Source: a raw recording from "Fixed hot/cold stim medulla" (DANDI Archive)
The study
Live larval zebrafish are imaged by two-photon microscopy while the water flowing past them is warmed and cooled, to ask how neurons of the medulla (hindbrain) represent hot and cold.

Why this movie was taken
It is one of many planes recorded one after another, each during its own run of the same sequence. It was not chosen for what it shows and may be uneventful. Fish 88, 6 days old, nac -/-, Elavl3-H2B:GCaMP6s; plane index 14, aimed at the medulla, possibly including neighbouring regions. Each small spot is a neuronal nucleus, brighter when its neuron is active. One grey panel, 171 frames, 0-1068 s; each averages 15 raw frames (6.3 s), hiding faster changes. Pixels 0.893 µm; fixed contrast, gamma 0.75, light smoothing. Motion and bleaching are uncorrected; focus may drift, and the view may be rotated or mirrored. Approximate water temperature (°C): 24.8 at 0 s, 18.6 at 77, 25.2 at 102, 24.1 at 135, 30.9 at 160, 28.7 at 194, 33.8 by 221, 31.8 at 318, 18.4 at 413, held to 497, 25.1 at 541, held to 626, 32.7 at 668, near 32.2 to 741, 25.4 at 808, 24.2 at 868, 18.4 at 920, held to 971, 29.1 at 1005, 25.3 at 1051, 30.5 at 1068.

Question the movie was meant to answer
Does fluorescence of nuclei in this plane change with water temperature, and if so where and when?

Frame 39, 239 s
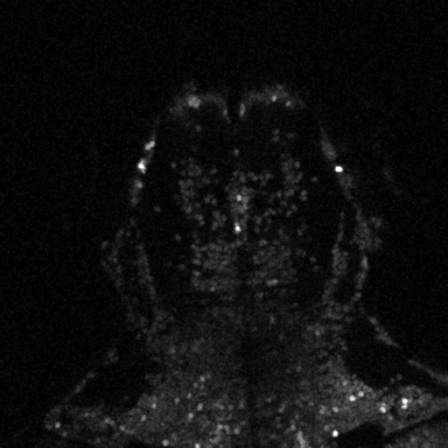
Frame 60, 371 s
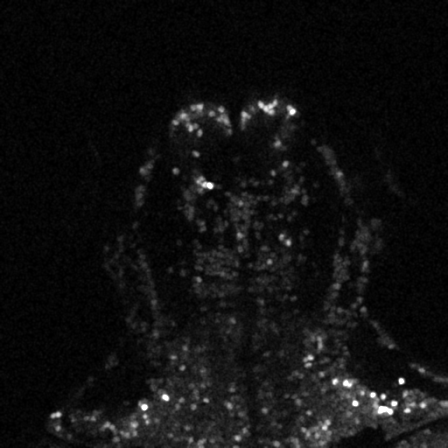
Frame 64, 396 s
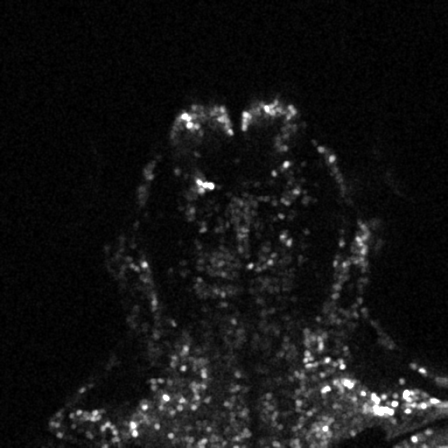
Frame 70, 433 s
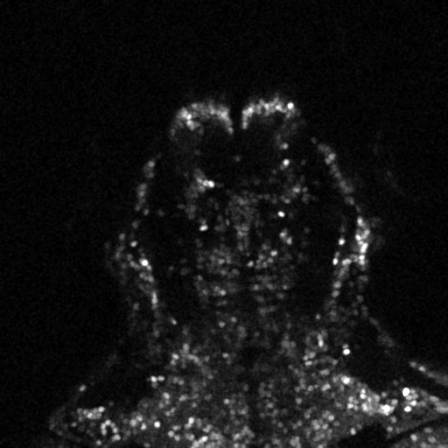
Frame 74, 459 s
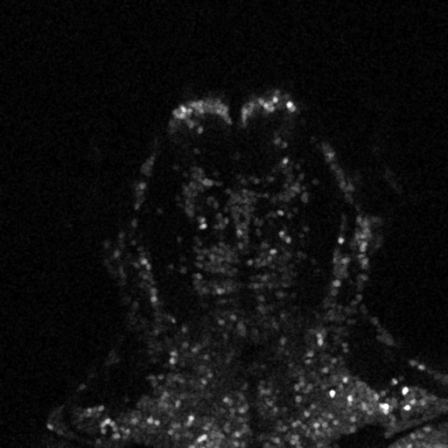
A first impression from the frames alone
Fast heating sets off brief one-sided bursts whose side changes between heating ramps. The frames show many row and broad-end nuclei brightening together on one side: the small cluster's side at 157-163 and 214-226 s, the dense cluster's side at 641-672 and 1068 s. The opposite rows stay nearly unchanged. Because the side switches, a fixed tilt, uneven expression or fixed lateralisation cannot be the cause. In other work, larval hindbrain neurons are tuned to turns toward their own side and an anterior hindbrain circuit alternates left and right. My inference is that fast heating engages or switches such a circuit. Movement was not recorded, and the last burst is cut off by the end of the movie.

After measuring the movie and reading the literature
One-sided hindbrain bursts while water heats up
In one young zebrafish, a patch of neurons deep in the hindbrain usually burst on just one side when the water warmed past about 30 °C, mostly on the right but clearly on the left at least once.

What cannot be tested comes first. Tail movement was not recorded, no other fish was imaged at this depth, and 15 raw frames are averaged into 6.3 s. Whether the bursts are motor, and which way the fish would turn, is untested. Averaging could merge a left burst and a right burst within 6.3 s, making an event look bilateral, but cannot make one side silent. Gamma was inverted, only 0.05% of pixels saturate, and choosing nuclei from a median image instead of a bright-frame image leaves the lock to heating intact. The clip's cut end leaves the last burst as one frame.

In the deep transverse rows the one-sided bursts are real. At 157 s, 29% of left nuclei and none of the right were active; at 647 s, none left and 43% right; at 1068 s, 6% and 43%. A fixed rule accepts 3 of the 4 claimed events. The one at 213-226 s is only left-biased. Frames passing the rule are 5 of 21 in the hot ramps and 1 of 150 elsewhere. The broad end brightens on both sides, which contradicts that part of the claim.

The tissue slides when temperature changes. Equal slides outside hot ramps produce no extra asymmetry here, though motion in depth cannot be removed.

A separate run of the same fish at plane 13 passes in 4 of 4 hot ramps, always on the right. This supports heat-linked one-sidedness and weakens side switching: over planes 14 and 13 there are 7 strict events in 8 hot ramps, six right and one left. Plane 13 also passes in 2 of 3 milder heating ramps, so a sharp 30 °C threshold holds only in plane 14. Plane 11 depends on settings. Consecutive bursts share a side in 5 of 7 pairs, as chance allows (p = 0.27). Pattern similarity between bursts is no greater on the active side for the two right events.

The likeliest cause, by inference, is a heat-provoked swim attempt seen in direction-tuned medullary cells. Dunn 2016, the nearest paper opened, places turn-tuned cells, mostly ipsilateral, in the inferior olive and near reticulospinal cells; Huang 2013 shows ventromedial cells silent for opposite turns. Heat experiments with tail recording have mapped heating-rate and directionality cells. A stable right bias with an exception remains a serious rival. An alternating circuit switched by heat is not needed, and published flip rates are too fast to link ramps minutes apart.

The record does not mention the effect. What is left as new is narrow: heat-linked, mostly right-sided row bursts in one fish, with one clear exception.

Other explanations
1. Right-biased response (sensory asymmetry, uneven flow or stable handedness) with occasional exceptions: about 20%. For: 6 of 7 strict events right, plane 13 all right; over the 10 hot-ramp events in three planes 7 of 10 right, p = 0.34. Against: the left event at 157 s is strong and its opposite side is silent.
2. Slow left/right turning circuit (ARTR) engaged or switched by heat, the first reader's mechanism: about 10%. Same-side consecutive pairs are 5 of 7, permutation p = 0.27, so no memory of side is shown; regular alternation is not seen. Published flip rates are 0.1-0.6 per s, and the ARTR is described dorsally in rhombomeres 2-3, unlike these rows.
3. Motion, tilt or focus: about 5%. Matched-shift frames show no asymmetry and sides differ for the same shift direction; a roll in depth during movement is not excluded. In plane 13 D correlates -0.33 with shift, as both follow heating, which goes partly against this dismissal.
4. Other causes, including eye movement: about 5%.
Within the leading reading, command, copy and sensory feedback cannot be told apart.

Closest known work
Nearest: PMC4841782 (Dunn 2016; passages opened). Same: hindbrain cells tuned to turn direction, mostly ipsilateral, in the ARTR, rhombomeres 4-6, inferior olive and near reticulospinal cells. Differs: spontaneous fictive swimming; the word search for heat and temperature returned no passage. Left as new: only that row cells of this kind of region burst one-sidedly during heating, in one fish, with direction of movement unknown.
PMC3752323 (Huang 2013; passages opened): ventromedial spinal projection neurons silent for contralateral turns, active for ipsilateral; visual and spontaneous turns.
PMC10310322 (MINE 2023; passages opened): heat stimuli, same indicator, tail recorded; hindbrain cells for heating rate, turn directionality, and heat with swim starts; no one-sided heat-locked bursts in the passages read.
PMC10171858 (2023; passages opened): ARTR left/right dynamics at set temperatures 18-33 °C.
PMC8456632 (2021; passages opened): turning and flipping rise with temperature; behaviour only.
PMC10545542 (2023; passages opened): V2a steering clusters, no heat in the passages read.
PMC4978520 (2016; abstract opening only): lateralised escape choice.

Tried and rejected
One-sided broad end: rejected, bilateral with small bias. Second claimed event as strictly one-sided: rejected by the fixed rule. Regular alternation, and persistence of side: not supported (5 of 7 same-side pairs, p = 0.27). A strict 30 °C threshold across planes: 0 of 3 milder ramps in plane 14, but 2 of 3 in plane 13 at the main setting. 'Only during heating': 1 of 150 other frames in plane 14 passes (408 s) and 5 of 150 in plane 13; these 5 include frames just after or in milder heating. Recurring cell sets, from pattern correlation: not shown. Plane 11 as a clean repeat: withdrawn, setting-dependent. Motion: no support in plane 14. Unregistered-row bands across all movies were noisy and not used.

